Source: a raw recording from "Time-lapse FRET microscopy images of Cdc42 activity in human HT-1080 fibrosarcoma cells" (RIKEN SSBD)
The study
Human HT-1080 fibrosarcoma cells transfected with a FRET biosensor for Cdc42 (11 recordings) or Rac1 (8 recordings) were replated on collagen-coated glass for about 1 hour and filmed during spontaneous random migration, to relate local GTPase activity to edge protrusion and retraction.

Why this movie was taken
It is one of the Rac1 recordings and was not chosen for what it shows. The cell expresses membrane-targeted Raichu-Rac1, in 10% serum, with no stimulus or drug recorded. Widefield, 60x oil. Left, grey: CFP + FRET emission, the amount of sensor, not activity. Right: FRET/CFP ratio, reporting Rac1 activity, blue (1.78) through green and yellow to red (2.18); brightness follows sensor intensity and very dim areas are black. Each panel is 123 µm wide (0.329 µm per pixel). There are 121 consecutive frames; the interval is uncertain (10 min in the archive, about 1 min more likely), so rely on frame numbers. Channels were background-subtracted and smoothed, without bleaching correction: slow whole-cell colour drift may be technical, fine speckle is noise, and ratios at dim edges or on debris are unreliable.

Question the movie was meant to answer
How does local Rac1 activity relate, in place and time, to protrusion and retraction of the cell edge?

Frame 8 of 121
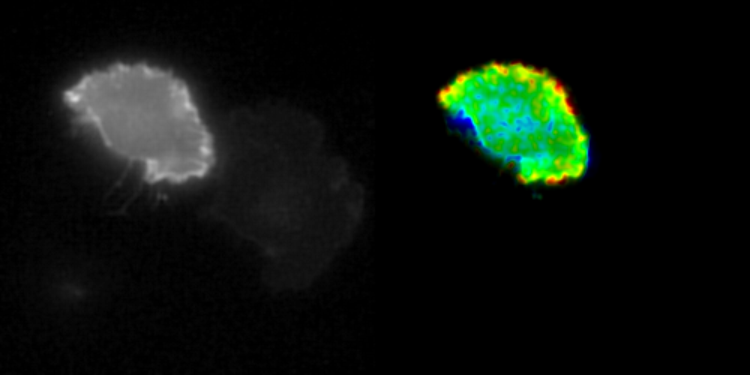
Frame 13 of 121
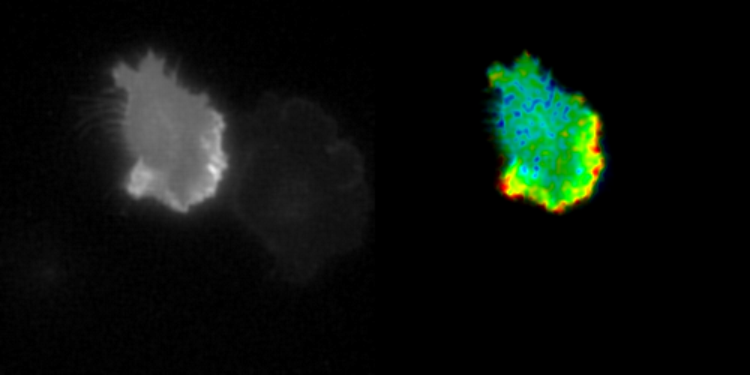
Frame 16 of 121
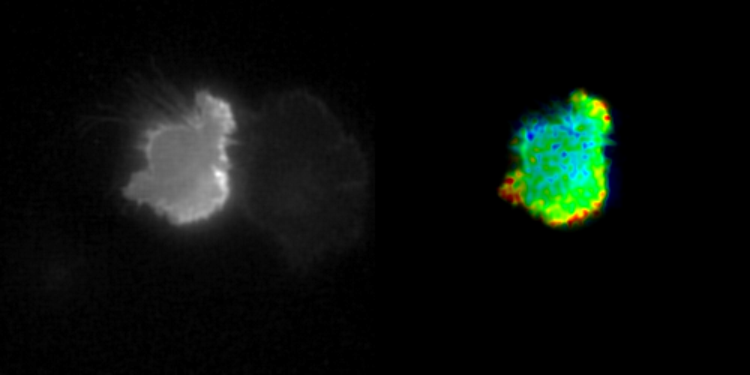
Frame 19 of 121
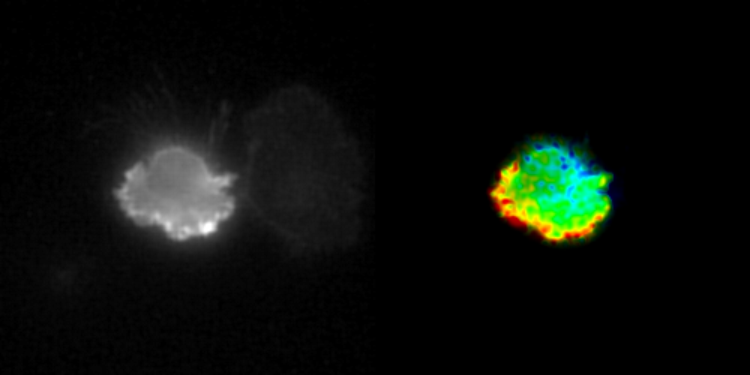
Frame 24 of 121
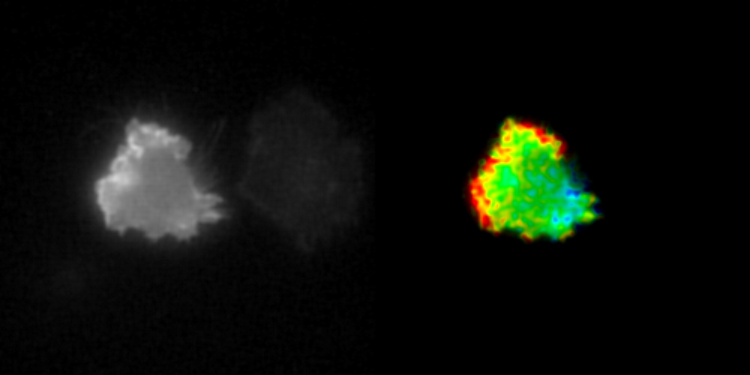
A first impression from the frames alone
The cell appears to retrieve membrane remnants it left behind when its front returns. Seen: the remnant left by the frame 50 tail release stays fixed through about frame 73, lies roughly 8 µm closer to the cell at frame 76, next to the Rac1-rich front, and is gone by frame 79. A fainter speck left near the first released tail (frames 4-8) may also shift toward the new lamella before disappearing by frame 11. Another remnant, left by the frame 29 collapse, is not revisited and stays put to frame 121. Established: migrasomes and torn membrane can remain on retraction fibres. Inference: a surviving tether or front filopodia may pull remnants back, so the cell would recycle or sense its own trail. Movement toward the cell before contact is more telling than simple overrunning.

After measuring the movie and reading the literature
Still-tethered fibre tips slide back to cell
A bright dot left behind by a migrating cancer cell sat still for about 24 frames at the end of a thin thread still running towards the cell, then slid about 9 micrometres roughly along that thread and met the cell as its front returned.

What could not be shown comes first. No marker tells what pulls the dot, whether it enters the cell, or whether it is a migrasome, and no repeat was found in three other movies with a weak search.

A migrating HT-1080 cell leaves retraction fibres where its tail was, some with a bright dot at the end. Of 9 such dots followed, 2 clearly slid to the cell before contact, 2 are ambiguous and 5 did not. They were not sampled evenly, so this is not a rate.

The reported dot is real. Left at frame 50, it rests within about 0.65 µm over frames 52-73, moves 0.6, 3.4, 7.2 and 9.1 µm by frames 74-77, and is lost at the cell at frame 78. It starts while 15-17 µm from the edge, and the front covers about 6 µm on the same line. A second dot in the same cell moves 4.7 µm at frames 38-39, before the front arrives. Fixed neighbours exclude stage drift.

The reading changes, because the main dot seems never to have been cut off. A line from it towards the cell exceeds matched away sectors in all 7 frames tested from 66 to 75, including during the move, and the slide follows it within about 20 degrees. The simplest account is that an adherent tip let go and was drawn in along a surviving fibre. Against a simple rule, another dot with a fibre stayed put, although the edge came within about 16 µm. In cell03 three dots stayed fixed and were overrun. Trail sensing or purposeful recycling is not supported. A new filopodium on the old line is not excluded.

Image processing is an unlikely source. The images are widefield and each frame is separate; smoothing (0.64 µm) and glare can hide a break in the fibre or the final contact, but cannot make a dot slide 9 µm past fixed neighbours. A change of height is not resolved.

The parts of the source paper searched do not discuss fibres or remnants. The nearest paper opened, PMC9950420, reports mobile puncta and precursors that shrink back on retraction fibres. What is left is a long-resting tip sliding to its own returning cell. A possibly closer 1997 report on nodules, cited in PMC11081009, could not be opened. It is a clean example of a known kind: a deposit that looks abandoned may still be attached.

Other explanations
1. A new filopodium from the returning front catches and reels in a detached dot. For: advancing Rac1-rich front, spikes nearby. Against: a line on nearly the same bearing is present from frame 52. About 0.13; a new filopodium running on the old line is not excluded.
2. Swelling sliding along a fibre anchored further out, as published for mobile puncta. Against: no line beyond A in the away sectors. About 0.07.
3. Free debris drifting. For: other debris moves in this field. Against: 24 frames of rest, motion on the fibre bearing, B and C fixed. About 0.04.
4. Stage drift or mere overrunning. Against, for A and E: fixed neighbours and movement before contact. Under 0.01. Overrunning does explain the cell03 dots.

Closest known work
Nearest opened: PMC9950420: small puncta move along retraction fibres, and some migrasome precursors shrink back. Same: mobile, reversible dots on fibres. Left as new: a long-resting fibre-tip dot sliding about 9 µm to its own returning cell.
PMC7617726 (opened in part): premigrasomes shrink back into fibres unless stabilised; no return to the cell body in the passage read.
PMC7614879 (opened in part): retraction fibres are tip-tethered and daughter cells respread along them. Differs: mitosis.
PMC6689027 (opened in part): filopodia retract and can pull a tip-bound bead from a trap; blocking myosin II slows free filopodia. Differs: bead, HeLa.
PMC11081009 (opened in part): cites Cramer and Mitchison 1997 on rearward flow of nodules in mitotic rounding, perhaps the true nearest precedent; PMC276063 could not be opened.
PMC9047267 and other migrasome reviews (search only): release and uptake by recipient cells; no retrieval by the same cell in abstracts seen.

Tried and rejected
Automatic linking missed A, so its negatives were discarded. A revised search found A but made false links; of its 5 flagged dots in the main movie, A, D and E were kept, (221,110) lies among crowded fibres and could not be followed by eye, and (123,219) moved away from the cell by 2.5 µm. Cell03 candidates at frames 92-105 and 101-114 are crowded fibres or cluster deformation, not clear retrieval. The tether test on the cell03 dots is uninterpretable because the dots lie in each other's search sectors. Rac1 was not tested; ratios on the dim dot are unreliable.

